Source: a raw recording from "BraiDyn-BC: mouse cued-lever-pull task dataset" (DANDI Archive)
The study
A shared dataset of 25 mice imaged over 15 sessions while learning to pull a lever with the right forelimb within 1 s of a tone, for water. It was collected to relate cortex-wide activity to movement and to behavioural change during learning.

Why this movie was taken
It is one excerpt of many, not chosen for its content. Awake, head-fixed female VGluT1-Cre::Ai162 mouse VG1-GC#130, 196 days old, training day 4. GCaMP6s in excitatory neurons reports population calcium, not single cells, through the intact skull. Olfactory bulbs top, visual cortex bottom, left hemisphere left. Left panel: blue-excited fluorescence, fixed contrast. Right panel: blue minus violet dF/F, against each pixel's 25th percentile in the clip, -5.3% (black) to +35.2% (white); some blood-flow signal remains on vessels. The clip runs 0-59.4 s, 199 frames about 0.3 s apart, each averaging 9 raw frames, so faster changes are blurred. No spatial scale. Tones (0.2 s): 3.9 and 56.3 s (successful pulls; water at 4.1 and 56.4 s) and 44.9 s (missed). Pulling and licking also occur in many bouts between tones, for example pulls at 22.1-25.3, 27.6-30.7 and 38.5-41.1 s. Load-sensor movement is highest at 24-26 s.

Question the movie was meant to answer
Does activity across the dorsal cortex change around tones, pulls, licks, water and body movement, and if so where and when?

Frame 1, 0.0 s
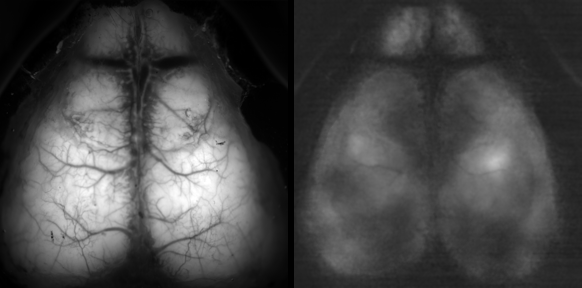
The dorsal cortex of this awake mouse is already active 3.9 s before the first tone, in a regional and roughly mirror-symmetric pattern. A lever pull is recorded at 0.0 s, so the clip probably opens during or just after a movement. Excitatory neurons carry GCaMP6s, which brightens as calcium enters during spiking, so each patch sums the cell bodies and neuropil of many neurons. Raw fluorescence shows the olfactory bulbs and both hemispheres beneath intact bone; haemoglobin in the midline sinus and surface veins absorbs light, so raw brightness does not rank areas by activity.

Normally, frontal motor areas and limb somatosensory cortex exchange signals during reaching and pulling, the lateral orofacial cortex takes part in licking, and visual and retrosplenial areas lie behind. Forelimb pathways are largely crossed, so right-limb pulls should engage the left hemisphere, although widefield studies often find movement activity on both sides. The experiment asks how tone, pull, lick and reward change this map.

Now dF/F is highest in paired central-lateral patches, probably limb somatosensory cortex, and is stronger on the right (about 22% against 15%). The olfactory bulbs are also raised, perhaps through sniffing, while medial frontal, midline and medial posterior cortex sit nearer baseline. The right-sided bias argues against a simple right-forelimb signal; posture or left-limb movement could contribute, but one frame cannot tell.

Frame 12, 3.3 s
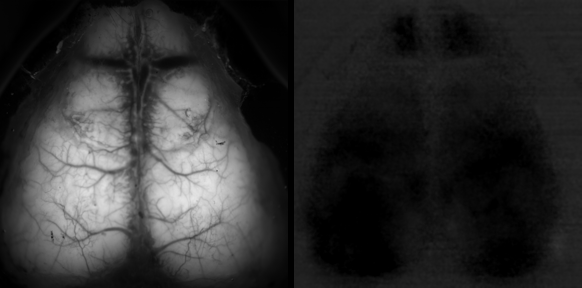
The cortex winds down in steps to a quiet, low-calcium state just before the first tone. Frontal and lateral excitatory populations fade within about 0.6 s, and the stronger right limb patch by 1.2 s, while the olfactory bulbs and left posterolateral cortex, probably visual, stay raised longer. That speed fits reduced spiking plus slow GCaMP6s decay, as the movement behind the 0.0 s lever pull ends.

The decline is not smooth. At 1.5-2.1 s smaller paired patches reappear, farther back and nearer the midline, probably in hindlimb or trunk somatosensory cortex; a small postural adjustment could drive them. The early right-sided bias is gone by then, so it was transient. By 2.7 s only faint medial frontal and posterior activity remains.

At 3.3 s the bulbs and almost all cortex lie below baseline, lowest in posterolateral and limb areas, while the midline stays nearest to it. Less movement, sniffing or arousal could explain this, though delayed blood-volume changes may deepen the dip. Nothing here shows widespread activation in anticipation of the tone.

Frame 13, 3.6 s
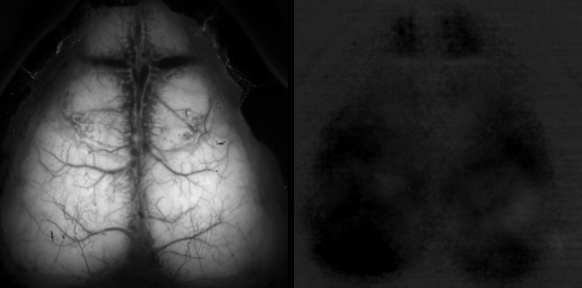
The cortex stays in its quiet state but begins a weak, patchy recovery, just before the 3.9 s tone. Excitatory populations in the right posterolateral cortex, probably near the border of visual, auditory and posterior whisker areas, climb from below baseline to about baseline. A smaller left patch, nearer the midline in probable trunk or parietal cortex, also lifts slightly, and central frontal cortex drifts back toward baseline.

Left posterolateral cortex, lateral somatosensory cortex on both sides and the olfactory bulbs remain low, so this is not a brain-wide arousal surge. The rise is only a few percent and is uneven between hemispheres, which suits spontaneous regional fluctuation or a slight whisker or postural movement; recovery of blood volume could add to it. Its position might tempt an auditory reading, but it appears before the tone. No focal rise in left forelimb cortex suggests that a pull is being prepared.

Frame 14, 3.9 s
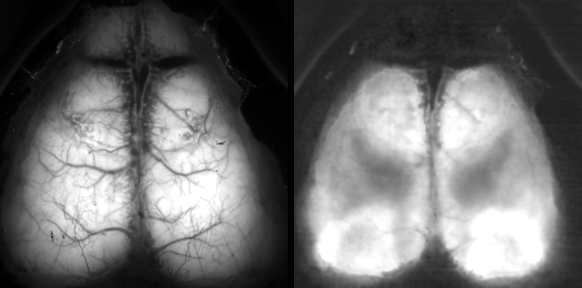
Excitatory neurons across nearly the whole dorsal cortex fire together at the tone, ending the quiet state within one 0.3 s step. Mean GCaMP6s signal over cortex jumps from about -3% to at least 26% in both hemispheres, and the raw fluorescence brightens too, so this is not just a product of the dF/F calculation. Such a steep rise needs near-synchronous spiking and is too fast for blood flow alone.

The response is strongest in posterior cortex on both sides, where parts reach the display limit, especially on the right. On the left it is brightest around probable primary visual cortex, in likely higher visual and adjoining auditory areas. Medial frontal motor cortex, the retrosplenial strip and the posterior whisker area also rise strongly. Probable limb and trunk cortex rises least, and the olfactory bulbs only return to near baseline.

This topography is unlike limb feedback. It could be tone-triggered alerting, but licking begins at 4.0 s and the pull and water follow at 4.1 s, all inside this frame's averaging window, so movement onset is an equally good trigger. In two other sessions from this mouse, seven tones evoked no comparable volley. No left-forelimb bias appears.

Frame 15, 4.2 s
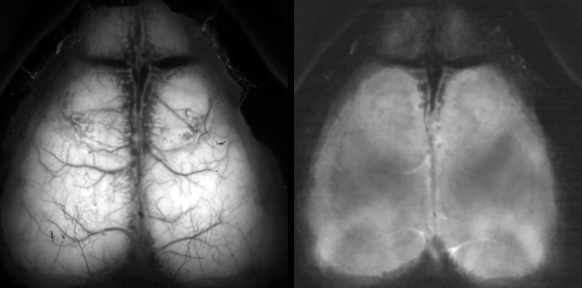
The tone-linked burst is already collapsing: within 0.3 s, excitatory populations in both hemispheres lose about a third of their rise, although they stay clearly above baseline. Raw fluorescence dims too, so calcium is probably clearing after a brief, synchronous volley. For slow GCaMP6s, so quick a fall suggests that spiking dropped sharply, perhaps through recurrent inhibition.

Visual and posterior whisker cortex falls furthest on both sides, by 40% or more of its rise, nearly restoring symmetry, while the rims of the probable visual areas and the frontal cortex remain relatively high. Probable limb and trunk cortex falls only about a fifth; instead of catching up, it was simply recruited less but now holds its signal better. Licking, pulling and water delivery have all begun by 4.1 s, yet none adds a distinct left-forelimb or lateral orofacial rise on top of the decay.

The olfactory bulbs, in contrast, rise modestly, possibly with sniffing. The midline sinus and the veins draining into it keep their signal as the tissue fades, so they now stand out; this is probably residual blood-volume or oxygenation signal, not neuronal firing.

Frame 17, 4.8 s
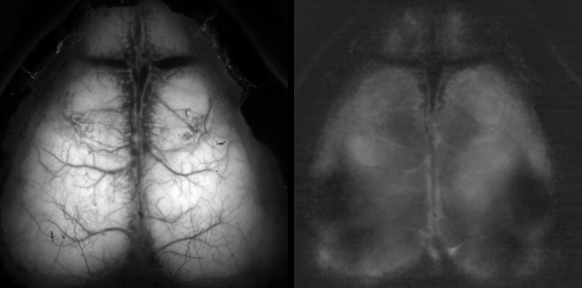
The tone-linked volley breaks up into regional activity: excitatory populations in visual and posterolateral cortex fall silent first, while lateral frontal and limb areas hold on. By 4.5 s posterior cortex has lost most of its rise, and by 4.8 s the posterolateral belt, probably auditory and posterior whisker cortex, sits around or slightly below baseline. Medial frontal cortex also drops sharply, leaving paired low patches beside the midline.

A compact patch in left central-lateral cortex, probably forelimb somatosensory, now stands out. The right counterpart is broader and reaches farther back, perhaps into hindlimb and trunk cortex. Because their neighbours are fading, these patches reflect sustained more than new firing. The left focus fits feedback from the right-forelimb pull, and bilateral anterolateral persistence fits licking after water, though posture could contribute to both. The global volley may have hidden these responses at 4.2 s.

The olfactory bulbs stay modestly raised, so they do not follow the cortical collapse.

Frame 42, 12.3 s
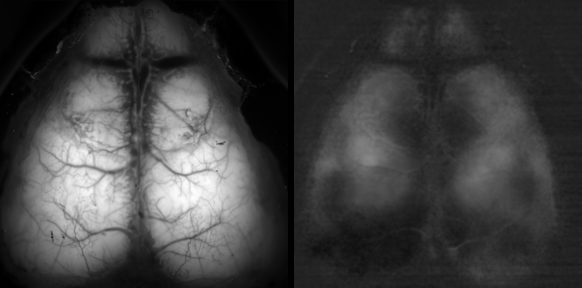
The limb-related network outlasts the tone response for as long as the mouse pulls and licks, shuts down, then switches on again with the next bout and no tone. Pulling and licking are recorded until 8.5 s. From 6.0 to 9.0 s excitatory neurons in probable forelimb, hindlimb and trunk somatosensory cortex stay active on both sides, while visual and posterolateral cortex first dips well below baseline, then recovers. The limb patches outlast the last pull by about a second and drop below baseline by 10.5 s. From 11.4 s they return, together with anterolateral frontal and probable orofacial cortex, as licking (from 11.1 s) and pulling (11.4-13.1 s) resume; medial frontal and visual areas stay low.

This recurring map therefore goes with movement, not with the tone. At this second onset left forelimb cortex leads, at about 14% against 7% on the right, as crossed control of the right limb would predict, and by 12.3 s the right side has partly caught up. Between 6.0 and 8.4 s the two sides match, so the bias is not a fixed feature of pulling.

The olfactory bulbs peak near 6.9 s, ease, then peak again at 9.3-9.6 s just after the bout ends, and dip below baseline by 11.1 s. Their late second peak suggests a drive partly separate from cortex, probably sniffing.

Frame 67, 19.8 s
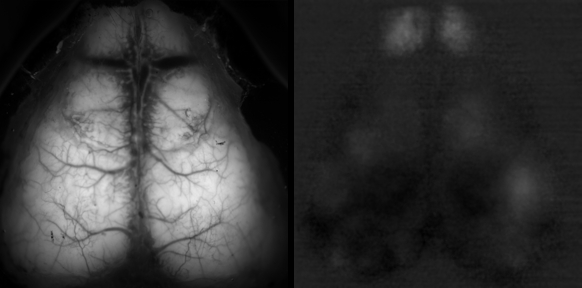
The cortex cycles through two more movement bouts, each opening with activity near the midline, then falls quiet. The limb and orofacial map fades after pulling stops at 13.1 s, and by 14.7 s the lateral sensorimotor populations lie below baseline. At 15.0 s, as a short pull and lick bout begins (to 15.5 s), retrosplenial and medial visual cortex stirs weakly. Limb and trunk cortex follows, peaking at 15.9 s, far more strongly on the right (about 23% against 13%), and is already fading at 16.2 s.

At 17.4-17.7 s excitatory neurons in medial frontal, retrosplenial and visual cortex switch on together on both sides, most strongly in right visual cortex, while limb and trunk cortex stays low. Pulling and licking are recorded from 17.6 to 18.5 s, so this volley starts just before or at movement onset. By 18.0-18.6 s the limb-orofacial map has replaced it, now brightest in left forelimb cortex. At 19.8 s only a right posterolateral patch, probably whisker cortex, stands out.

The 17.4 s map resembles a weaker version of the 3.9 s response, so that topography is not specific to sound; it may mark arousal or preparation for movement. The olfactory bulbs peak at 13.2 and 19.2-19.5 s, each time just after a bout ends, so their drive appears delayed rather than independent of behaviour.

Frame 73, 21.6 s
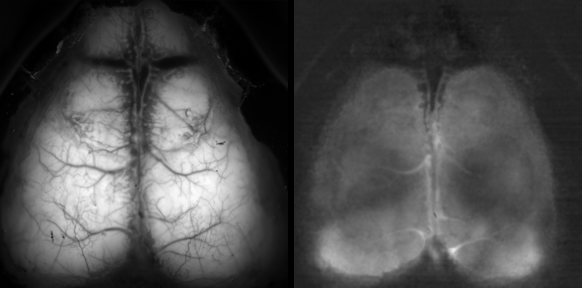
The cortex sinks into a deeper quiet state, then fires a near-synchronous, roughly mirror-symmetric volley with no tone. The right whisker patch and olfactory bulb signal fade by 20.4 s, and much of the lateral and posterior cortex lies below baseline. Visual cortex stirs faintly at 20.7-21.0 s, left first. Within the next 0.3 s, excitatory populations in medial frontal, retrosplenial and visual cortex jump together by 10-17%, while probable limb and trunk cortex stays near baseline. At 21.6 s the medial and visual areas hold that level as limb and lateral cortex fill in behind them, suggesting a spread into sensorimotor areas.

This stronger return of the 17.4 s map supports a pre-existing network that needs no tone. Licking is recorded from 21.5 s and pulling from 22.1 s, so the volley starts just before or at lick onset and before the pull; arousal or preparation of the coming bout is plausible, though an unmeasured movement could also trigger it. The bulbs stay low throughout, so they are not part of it. The midline veins brighten at 21.6 s beyond the neighbouring tissue, so a blood signal may contribute to the late spread.

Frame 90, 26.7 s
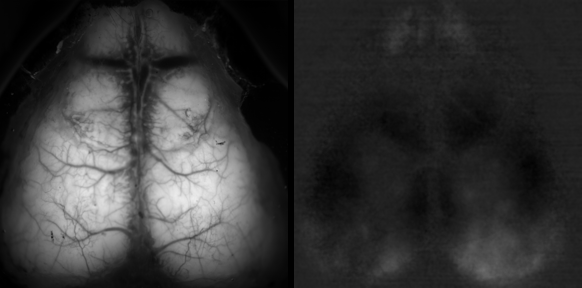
The pull bout carries the cortex from the medial frontal-visual volley into the limb-orofacial state, then back to quiet. By 22.5 s excitatory neurons in anterolateral frontal and limb cortex are active, with bilateral foci at the lateral margin, probably orofacial cortex, while visual cortex and paired medial frontal zones fall. The limb patches strengthen to 24.0 s, when the right is ahead, although averaged over the bout the two sides match. Right-forelimb pulling thus engages both hemispheres, and a momentary bias is a poor guide to which limb is working.

As load-sensor movement peaks, activity shifts backward: frontal cortex eases from 23.4 s and is weak by 24.9 s, while lateral, probable whisker and posterior cortex rises. Licking stops at 23.9 s but pulling continues to 25.3 s, so the frontal fall may follow the end of licking, while limb cortex stays active with the lever. By 25.8 s frontal cortex is at or just below baseline, with limb and visual cortex still raised. Sensory feedback or arousal could sustain them. The bulbs climb to a peak near 25.8 s, perhaps through sniffing. At 26.7 s, between bouts, only visual cortex, mainly right, and the bulbs remain weakly raised.

The bright midline sinus, strongest at 21.9-22.2 s, is a vascular signal.

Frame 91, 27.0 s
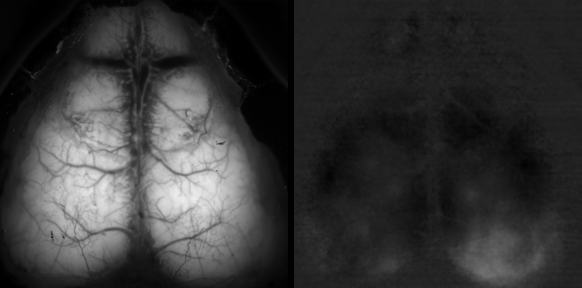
The cortex remains in its quiet state between pull bouts, with activity narrowing to right visual cortex. Excitatory neurons there hold or slightly strengthen their signal in a compact patch, probably primary visual cortex, while the weaker left visual patch fades. Because GCaMP6s calcium signal would otherwise decay, the persistent right patch probably reflects continued firing and not just a remnant of the earlier posterior activity. Visual input from the left eye could drive it, but so could a local spontaneous fluctuation; no stimulus record separates these.

The olfactory bulbs fall to around baseline, ending the rise that peaked near 25.8 s, perhaps as sniffing eases. Medial frontal, lateral somatosensory and much of retrosplenial cortex stay below baseline, and a small spot in right probable trunk or parietal cortex is only marginally raised. About 0.6 s before the next listed pull, neither left forelimb cortex nor the bilateral medial frontal-visual network shows preparatory activation.

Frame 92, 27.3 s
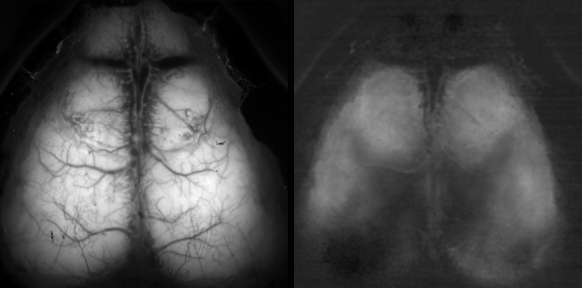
Excitatory populations across frontal motor cortex switch on together on both sides, within one 0.3 s step and just before the pull listed at 27.6 s. A lateral belt, probably whisker and orofacial somatosensory cortex, rises with them. The abrupt onset, with slight frontal brightening in the raw fluorescence, suits synchronous spiking better than blood flow alone.

A darker wedge between the frontal and lateral zones, perhaps limb somatosensory cortex, is recruited less, and retrosplenial and medial parietal cortex stay near baseline. Right visual cortex weakens to a faint rim, while left posterolateral visual cortex dips below baseline, and the bulbs stay low. Motor output or preparation with whisking or licking could therefore lead limb feedback, although frame averaging may include the earliest movement.

The frontal map is nearly symmetric, with no clear left-forelimb bias. Because visual and retrosplenial cortex do not join, the volley seen before the 22.1 s pull is not a necessary prelude to pulling.

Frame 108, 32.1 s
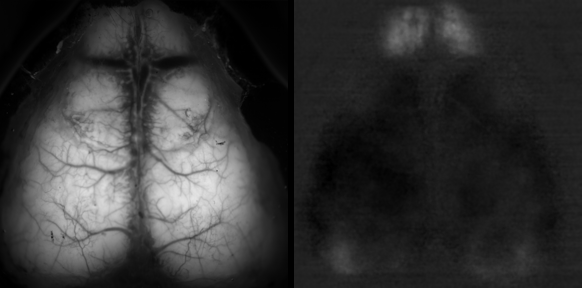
The second pull bout repeats the first one's order: limb-orofacial activation, a backward shift, then quiet. By 28.2 s excitatory neurons at the lateral margins, probably orofacial cortex, and in limb cortex are active, while paired medial frontal zones have dropped. The right limb patch peaks at 28.8-29.1 s, at about 27% against 19% on the left despite right-forelimb pulling, so posture or the left limb probably contributes.

Frontal cortex fades by 29.7 s, just after licking stops (29.5 s) and a second before the pulling ends, and dips below baseline by 31.2 s. As in the previous bout, frontal activity thus ends closer to licking than to pulling. Limb and visual cortex outlast it, perhaps through sensory feedback or arousal, until 32.1 s, when almost all cortex lies below baseline except small visual remnants, mainly left. The midline veins turn from bright to dark, so blood-volume change may deepen this dip.

The olfactory bulbs rise from 28.8 s, peak around 30.6-31.2 s and outlast cortex. Their late rise in both bouts suggests a delayed link to behaviour, perhaps through sniffing.

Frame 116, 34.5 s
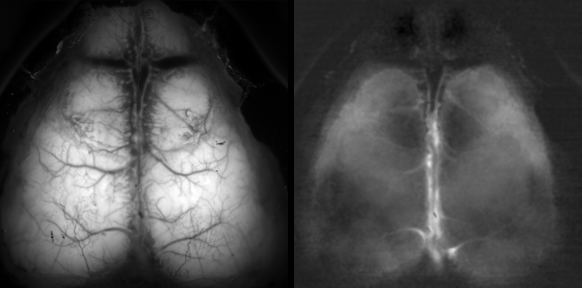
The cortex stays in its post-bout quiet state for about 1.5 s, then switches on again across both hemispheres as the mouse starts a new pull and lick bout at 34.1 s. The lateral sensorimotor dip is deepest from 32.4 to 33.0 s while the olfactory bulbs fade. Excitatory neurons in paired medial posterior cortex, probably retrosplenial and adjoining visual areas, stir first, climbing from 32.7 s to about 5% by 33.3 s and holding. Frontal and lateral cortex rises together at 33.9-34.2 s, and by 34.5 s probable orofacial and limb areas strengthen while paired medial frontal zones and posterolateral cortex lag.

This again is the limb-orofacial state with movement and no tone. The posterior stirring leads the bout by about a second and could reflect arousal or preparation, though it is weak.

The midline sinus and its draining veins brighten sharply, as at 22.2 s, and well beyond the neighbouring tissue. A fast venous change at movement onset is the likeliest cause, so part of the diffuse cortical rise may not be spiking. The bulbs fall below baseline as cortex activates, consistent with their rise coming late in bouts.

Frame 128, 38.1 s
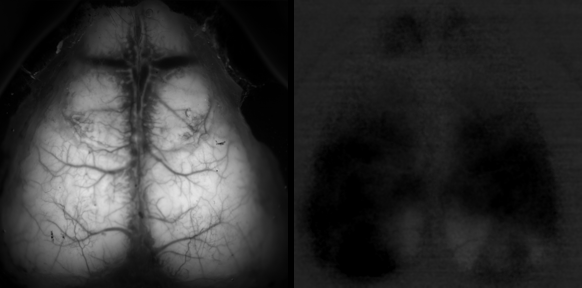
The cortex completes another limb-orofacial episode, during pulling recorded at 34.1-35.8 s, then visual cortex fires a brief, lopsided burst. To 35.1 s excitatory neurons in frontal, limb and lateral orofacial cortex strengthen on both sides, and they keep much of that signal at 35.7 s while the midline veins fade. This mismatch makes a vascular origin for the cortical rise less likely. Licking stops at 35.5 s and frontal activity drops by 36.3 s, leaving lateral and left visual cortex raised as the olfactory bulbs peak. The backward shift and late bulb rise thus repeat in a third self-paced bout.

After near-quiet at 36.9 s, with a faint right visual focus, visual cortex surges to a peak at 37.5 s, far more strongly on the right (about 22% against 7%). Retrosplenial cortex joins, medial frontal cortex only weakly, and limb cortex stays low, so this network can be recruited unevenly. No pull or lick accompanies it. Left-eye input or spontaneous synchrony could explain the bias. By 38.1 s the burst has collapsed and lateral cortex and left visual cortex are well below baseline, perhaps through post-burst suppression, with blood volume contributing. No forelimb focus yet precedes the 38.5 s pull.

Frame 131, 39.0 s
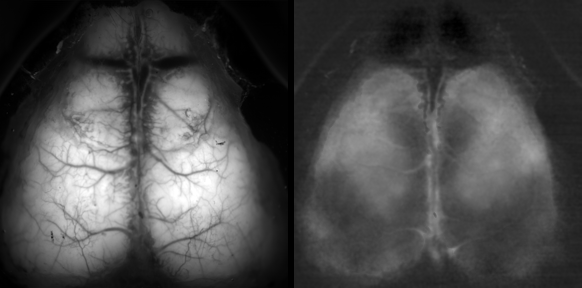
The cortex leaves its post-burst quiet and enters the limb-orofacial state as the recorded pulling and licking begin at 38.5 s. At 38.4 s the visual remnants have faded and lateral and posterior cortex is still suppressed. By 38.7 s excitatory populations in frontal, limb and lateral cortex rise together on both sides, and they strengthen sharply by 39.0 s, with a focus at the right lateral margin, probably orofacial cortex. Visual and posterolateral cortex recovers only weakly, paired medial frontal zones stay less active, and the bulbs remain low, as early in previous bouts.

The visual burst had collapsed about half a second earlier, so it did not flow directly into this activation. The near-symmetric map probably combines motor output, limb feedback and licking, not a specific right-forelimb signal.

The midline veins first show at 38.4 s, jump with cortex at 38.7 s, then change little as cortex climbs. A vascular response to this activation would normally lag it, so the veins more likely respond to the movement itself, perhaps through venous pressure.

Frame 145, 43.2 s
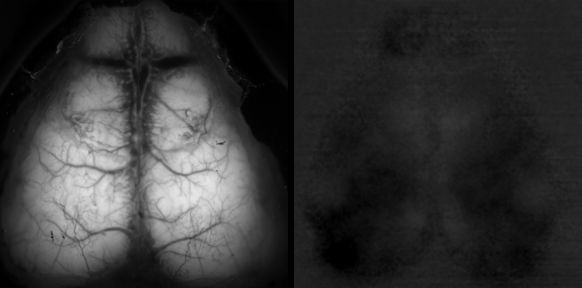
The limb-orofacial network stays active through the third listed bout, dips, rallies with a last burst of licking, then shuts down about a second after pulling ends at 41.1 s. At 39.6-39.9 s excitatory neurons in frontal, limb and probable orofacial cortex peak on both sides, while paired medial frontal zones stay low. By 40.5 s, a second after the first licking stops, the diffuse activity has eased to foci, including small bilateral posterolateral ones, probably auditory, perhaps driven by self-made sound. Licking returns at 40.7-41.0 s and forelimb and orofacial cortex recovers by 41.4 s, more on the left (about 17% against 12%). Frontal and limb patches are both still active at 41.7 s.

By 42.6 s limb cortex is at or below baseline, leaving only weak lateral, probably whisker, medial frontal and visual patches; at 43.2 s nearly all cortex is quiet, lowest in left posterolateral visual cortex.

The olfactory bulbs again rise late, but do not outlast cortex: they are just below baseline by 42.6 s. The midline veins fade, flash at 40.8-41.1 s with the returning licks and vanish by 41.7 s. That is faster than ordinary activity-driven blood flow; a venous pressure change with the movement could explain it.

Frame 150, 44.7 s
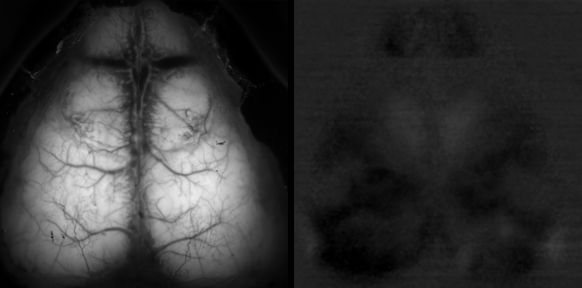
The cortex stays in its low-calcium state up to the missed tone at 44.9 s, but the quiet reorganises itself. By 43.5 s excitatory populations in limb, trunk and lateral somatosensory cortex sink further below baseline on both sides, while left posterolateral visual cortex recovers. The most lateral populations regain some signal from 44.1 s, leaving the dip concentrated in probable trunk and parietal cortex.

Weak paired activity appears in medial visual or retrosplenial cortex and at the far posterolateral margins, probably temporal or auditory association cortex, peaking at 44.1 s. It fades as paired medial frontal cortex stays slightly raised and left visual cortex sinks again. This resembles a faint, uncoordinated version of the medial frontal-visual network, perhaps spontaneous or arousal-linked; no volley develops.

The olfactory bulbs rise briefly at 43.8 s during cortical quiet, then drop below baseline. A sniff could explain this, restoring some support for a partly separate drive. No forelimb preparation or tone response is visible yet.

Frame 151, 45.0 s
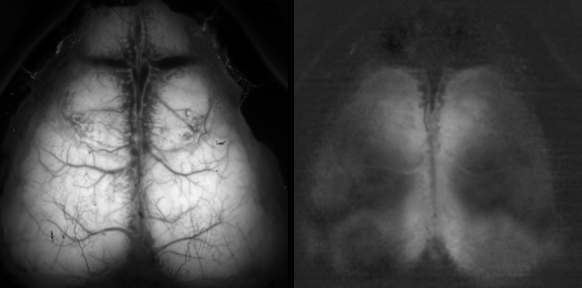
Excitatory neurons in the medial frontal-retrosplenial-visual network fire together as the missed tone sounds at 44.9 s, lifting the cortex out of quiet within one 0.3 s step. GCaMP6s signal rises by about 13% on both sides along a continuous medial band, from frontal motor cortex through retrosplenial to medial visual cortex. The midline sinus stays darker than the tissue beside it, so the band is mainly neuronal rather than venous.

Probable limb and trunk cortex and lateral cortex rise only about half as much, to 3-4%, and the olfactory bulbs remain low. Visual recruitment looks broader on the right, partly because left posterolateral visual cortex was more suppressed beforehand.

This is a weaker, more restricted version of the 3.9 s response. With no successful pull or water here, neither is needed to recruit this network. But licking is recorded from 45.0 s, in this same frame, so the volley may belong to the start of a movement bout rather than to the sound. The 17.4 and 21.3 s volleys also came just before or at lick onset without a tone, and in two other sessions from this mouse seven tones, two of them missed, evoked no such volley. A tone that triggers both licking and the volley remains possible.

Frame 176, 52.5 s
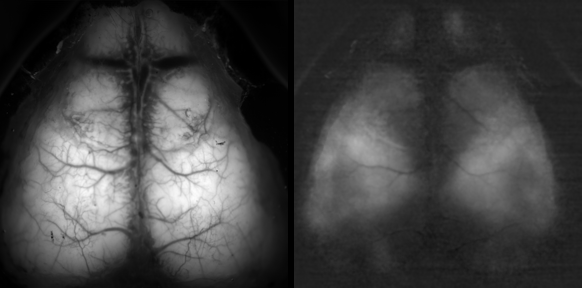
The missed tone is followed by a full sensorimotor episode, so the failed trial does not reflect a silent cortex or an idle mouse. Licking runs from 45.0 to 46.5 s, and pulling begins at 46.0 s, about 1.1 s after the tone and so just too late for water. By 46.2 s the medial band has given way to frontal, limb and lateral activity, strongest in right limb cortex, while paired medial frontal zones drop. Those excitatory populations were already rising at 45.3-45.6 s, during licking but before the pull.

The familiar backward shift follows. Frontal cortex weakens from 46.8 s, after licking stops, while pulling continues to 48.4 s. By 47.4 s limb foci stand out on both sides as visual cortex and the olfactory bulbs rise. At 48.6 s frontal cortex is near baseline, while limb cortex, visual cortex (mainly left) and the bulbs remain active. By 50.1 s only a right visual focus escapes the widespread quiet.

A second limb-orofacial episode starts at 50.7-51.0 s with no tone, as licking (50.8-51.9 s) and pulling (51.0-52.5 s) resume. At 52.5 s limb and lateral somatosensory cortex remains strong, frontal cortex eases, visual cortex stays quiet, and the bulbs climb from below baseline. This again suits movement followed by feedback, with sniffing perhaps driving the later bulb rise.

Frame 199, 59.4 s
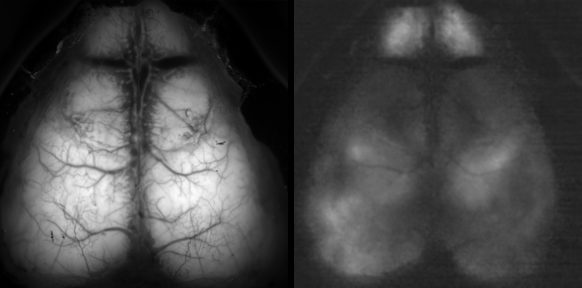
The cortex enters the limb-orofacial state before the last tone, so the successful trial begins from an active network, not from quiet as at 3.9 s. After the 52.5 s episode, frontal and lateral populations sink below baseline by 53.7 s, leaving weak left visual activity while the bulbs dip below baseline by 54.3 s. From 54.9 s medial, frontal and lateral excitatory neurons rise together, about half a second before licking is recorded at 55.4 s. By 55.8 s frontal, limb and lateral cortex is strongly active and the midline veins flash, so movement was under way before the 56.3 s tone. A pull and water only about 0.1 s after the tone fit this: the rewarded pull was probably not a reaction to sound.

The frames from 56.1 to 57.0 s show no tone volley: medial frontal and retrosplenial cortex barely changes at first, and visual cortex falls. The same limb-orofacial map simply strengthens, especially in right limb cortex (about 34% against 24%). The backward shift follows: frontal cortex fades by 59.4 s, leaving limb foci, left posterolateral cortex and strongly raised bulbs, perhaps through feedback and sniffing. Across the clip, maps track licking and pulling more consistently than the tone or pulling side.

